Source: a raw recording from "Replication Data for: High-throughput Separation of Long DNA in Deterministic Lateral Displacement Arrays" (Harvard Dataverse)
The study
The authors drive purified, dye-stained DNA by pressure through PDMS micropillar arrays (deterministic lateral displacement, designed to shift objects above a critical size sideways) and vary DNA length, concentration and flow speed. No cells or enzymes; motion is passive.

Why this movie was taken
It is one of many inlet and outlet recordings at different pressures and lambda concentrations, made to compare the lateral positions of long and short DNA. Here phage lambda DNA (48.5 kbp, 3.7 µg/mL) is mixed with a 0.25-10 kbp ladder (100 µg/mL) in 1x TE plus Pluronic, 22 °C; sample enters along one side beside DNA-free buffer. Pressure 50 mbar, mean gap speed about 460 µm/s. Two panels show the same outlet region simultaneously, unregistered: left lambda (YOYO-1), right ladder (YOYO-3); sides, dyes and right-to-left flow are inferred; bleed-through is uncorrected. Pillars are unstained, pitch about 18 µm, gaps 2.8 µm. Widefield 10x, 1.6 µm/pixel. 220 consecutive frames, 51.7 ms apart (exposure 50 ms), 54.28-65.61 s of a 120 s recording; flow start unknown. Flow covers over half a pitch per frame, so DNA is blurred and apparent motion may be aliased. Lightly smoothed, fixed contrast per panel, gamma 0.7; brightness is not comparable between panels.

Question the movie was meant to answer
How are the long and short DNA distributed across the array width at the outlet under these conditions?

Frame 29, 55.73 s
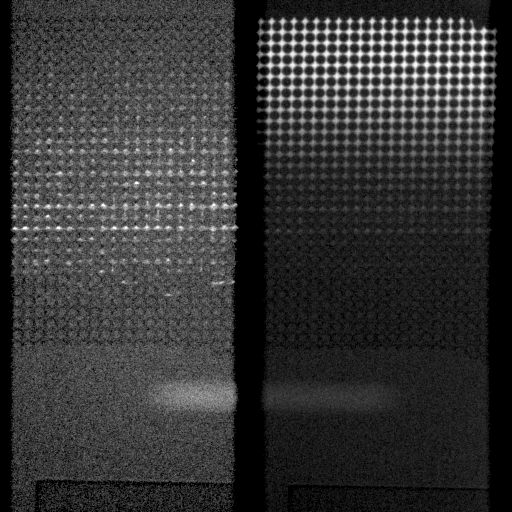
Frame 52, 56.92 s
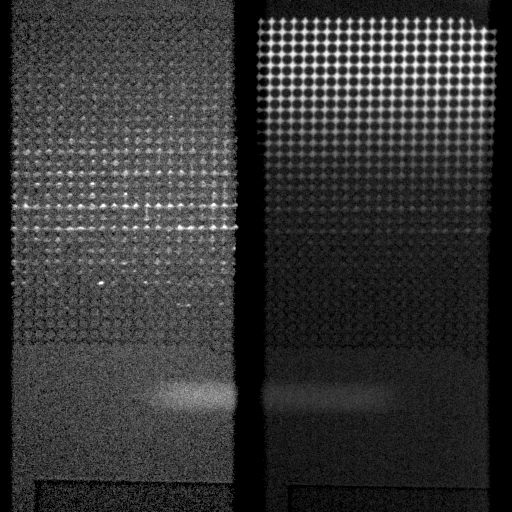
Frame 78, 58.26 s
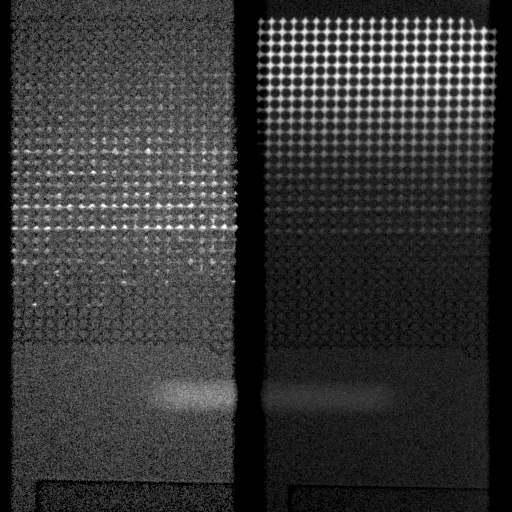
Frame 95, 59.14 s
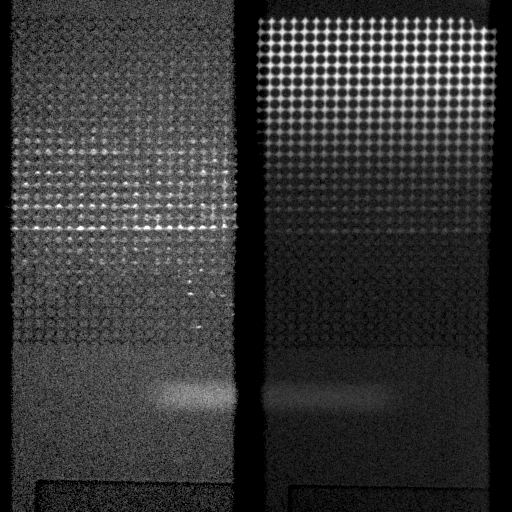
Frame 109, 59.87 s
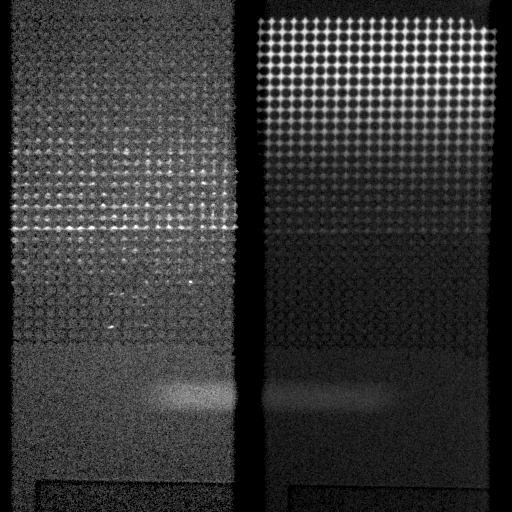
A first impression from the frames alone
Cross-flow lambda streaks return to nearly the same column over about 9 s. The notes treat an early streak (about 55.6-56.9 s) and a late streak (about 62.8-64.2 s) as separate events. In the close-ups both sit at the same column to within about a pitch, and a streak is also there near 58.8-59.1 s. The row differs by about one between early and late. Carried coils would clear the site in about 0.1 s. A hooked molecule would be expected to stretch along the flow, but these streaks lie across it, in the slow space between successive pillars of one row. My inference is that a local feature (damaged or dirty pillar, adhered DNA, altered gap) repeatedly draws DNA into that space. Other streaks occur elsewhere, more often in the upstream half, so this site may only be the clearest of several.

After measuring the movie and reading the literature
DNA creeps sideways through slow gaps between pillars
Bright streaks do come back at one column of the pillar array, but 6 of the 12 upstream columns do the same, and the streaks creep sideways at about the slow speed expected from the array's built-in tilt, so a damaged or sticky pillar at that column is not needed, although a weak one is not ruled out.

Long DNA in this array travels mostly in lanes of bright nodes; now and then a thin streak lies across the flow in the narrow space between successive pillars. The first reader saw such streaks return to one column over about 9 s and proposed a local fault there.

The limits come first. The pillars could not be inspected, the local flow was not measured independently, only 11 s of a 120 s recording was available, and the same pillar could not be found in other movies. My shuffle test reliably detects only a strong trap. The gap-to-gap pattern persists through the movie more than chance allows, so unequal gaps, or a static optical pattern, remain open.

The observation holds: column 13 has nine streak episodes in two gap rows, covering all three windows, and its lower gap shows the largest excursion in the field.

The return is not special. Six of 12 upstream columns are occupied in all three windows; random time shifts give 4.7 and include column 13 half the time. Its occupancy, 61%, equals the mean shuffled maximum, and column 19 is busier. Its amplitude is matched in 32% of shuffles.

Clearance in 0.1 s is expected for the main gaps, not these. With a row shift of 1/50, about one fiftieth of the flow passes a cross-flow gap, so 9 um/s on average and about 14 um/s mid-gap is expected (inference). Streaks creep toward the sample side: 149 of 176 events and 103 of 110 gaps in this movie, including 8 of 9 episodes at column 13, with no such delay in DNA-poor rows. The speed is about 15 um/s, rising to 31 um/s at 100 mbar and 56-62 um/s at 200 mbar, 1.6 to 2.0 times gap speed/50 in 4 of 5 movies. The direction repeats in 4 of 4 other movies, though at 1000 mbar the delay is under a frame and only 89 of 120 gaps agree. The three concentrated movies also share pulses between columns.

Against this reading: 27 events do not move as expected, the late stay at column 13 is slower than typical, the left half of the view gives only a weak delay, and lambda and ladder co-vary at that one gap, which bleed-through could cause.

What is seen is directional, pressure-dependent creep. That it is carried by the array's sideways flow is inferred from the speed. The nearest paper, the source itself, already describes DNA in slow zones stretched across the flow; only timing and speed are added. The finding is real but ordinary, and a fault at this column is not supported.

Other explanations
1. Local defect or adhered DNA at column 13 as the main cause: about 7%. For: tallest excursion, slow late stay, persistent gap map. Against: recurrence, occupancy and amplitude within nulls; 8 of 9 episodes translate; (8,13) is sixth in excess mean signal, after (7,12), (7,18), (8,18), (7,13), (10,18); ladder residual there 0.2 (spread 0.5), lambda-ladder map correlation 0.11, p = 0.23. The ladder is weak there, registration is approximate, and at (8,13) alone ladder and lambda do co-vary (r 0.40; bleed-through would do this).
2. Uneven gaps across the array (fixed streamline phase or small size differences), on top of the main explanation: about 30%. For: persistence above null. Against: leakage of light from neighbouring nodes and pixel sampling could give a static pattern; baseline-subtracted maps showed almost no first-to-last correlation (0.02).
3. Hooked or tethered lambda: about 4%. For: 3 of 176 events last 36 frames or more. Against: net translation.
4. Illumination, focus, drift, display: about 3%. For: background and streaks both increase upstream. Against: directional motion, near-zero drift, no lag in DNA-poor rows.
5. Elastic vortices or waves: about 1% in this dilute movie.

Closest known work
Nearest: PMC9611613 (opened; source paper): same device type and DNA, slow zones and perpendicular stretching already described; left as new, in the parts I read, is only the gap-by-gap timing and the crossing speed scaling with pressure.
PMC10893274 (opened at keyword passages): stagnation zones between pillars along the flow, DNA build-up and shedding; differs in 400 ug/mL lambda, elastic vortices at high flow velocity, quadratic and hexagonal arrays.
PMC10603618 (abstract only): pillar symmetry and viscoelastic DNA waves, concentrated-solution effect.
PMC6630740 (abstract only): simulated zigzag and displacement modes by row shift; red blood cells.
The 1/N flux estimate is my inference from DLD geometry; I did not locate it in a paper.

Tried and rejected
Time-shift and site-shuffle nulls for return, occupancy and amplitude: all within null. Injected-trap control: detected at 60% and 80% added blocks, borderline at 20% (0.74 against 0.73), missed at 40% (0.70 against 0.71), single draws. Persistence by rank correlation of baseline-subtracted maps -0.24 to 0.25, raw means 0.32-0.56 and fluctuations 0.10-0.29. Single-gap lags scatter from -26 to +12 frames; (8,13) gave -12, r 0.34. Left half of the main movie: weak lag (r 0.045, CI -16 to -1), so the speed rests on columns 10-19. First lattice fit of the dilute 200 mbar movie was wrong and refitted. Adjacent-column correlation 0.15-0.30 in the three concentrated movies, 0.02 and 0.08 in the dilute ones.
Data handling: 50 ms exposure averages most of a frame, and gamma was inverted approximately; neither would create a delay that goes one way and shortens with pressure. The 11 s excerpt does limit the test of long-term return. Widefield projection cannot tell one molecule from several.

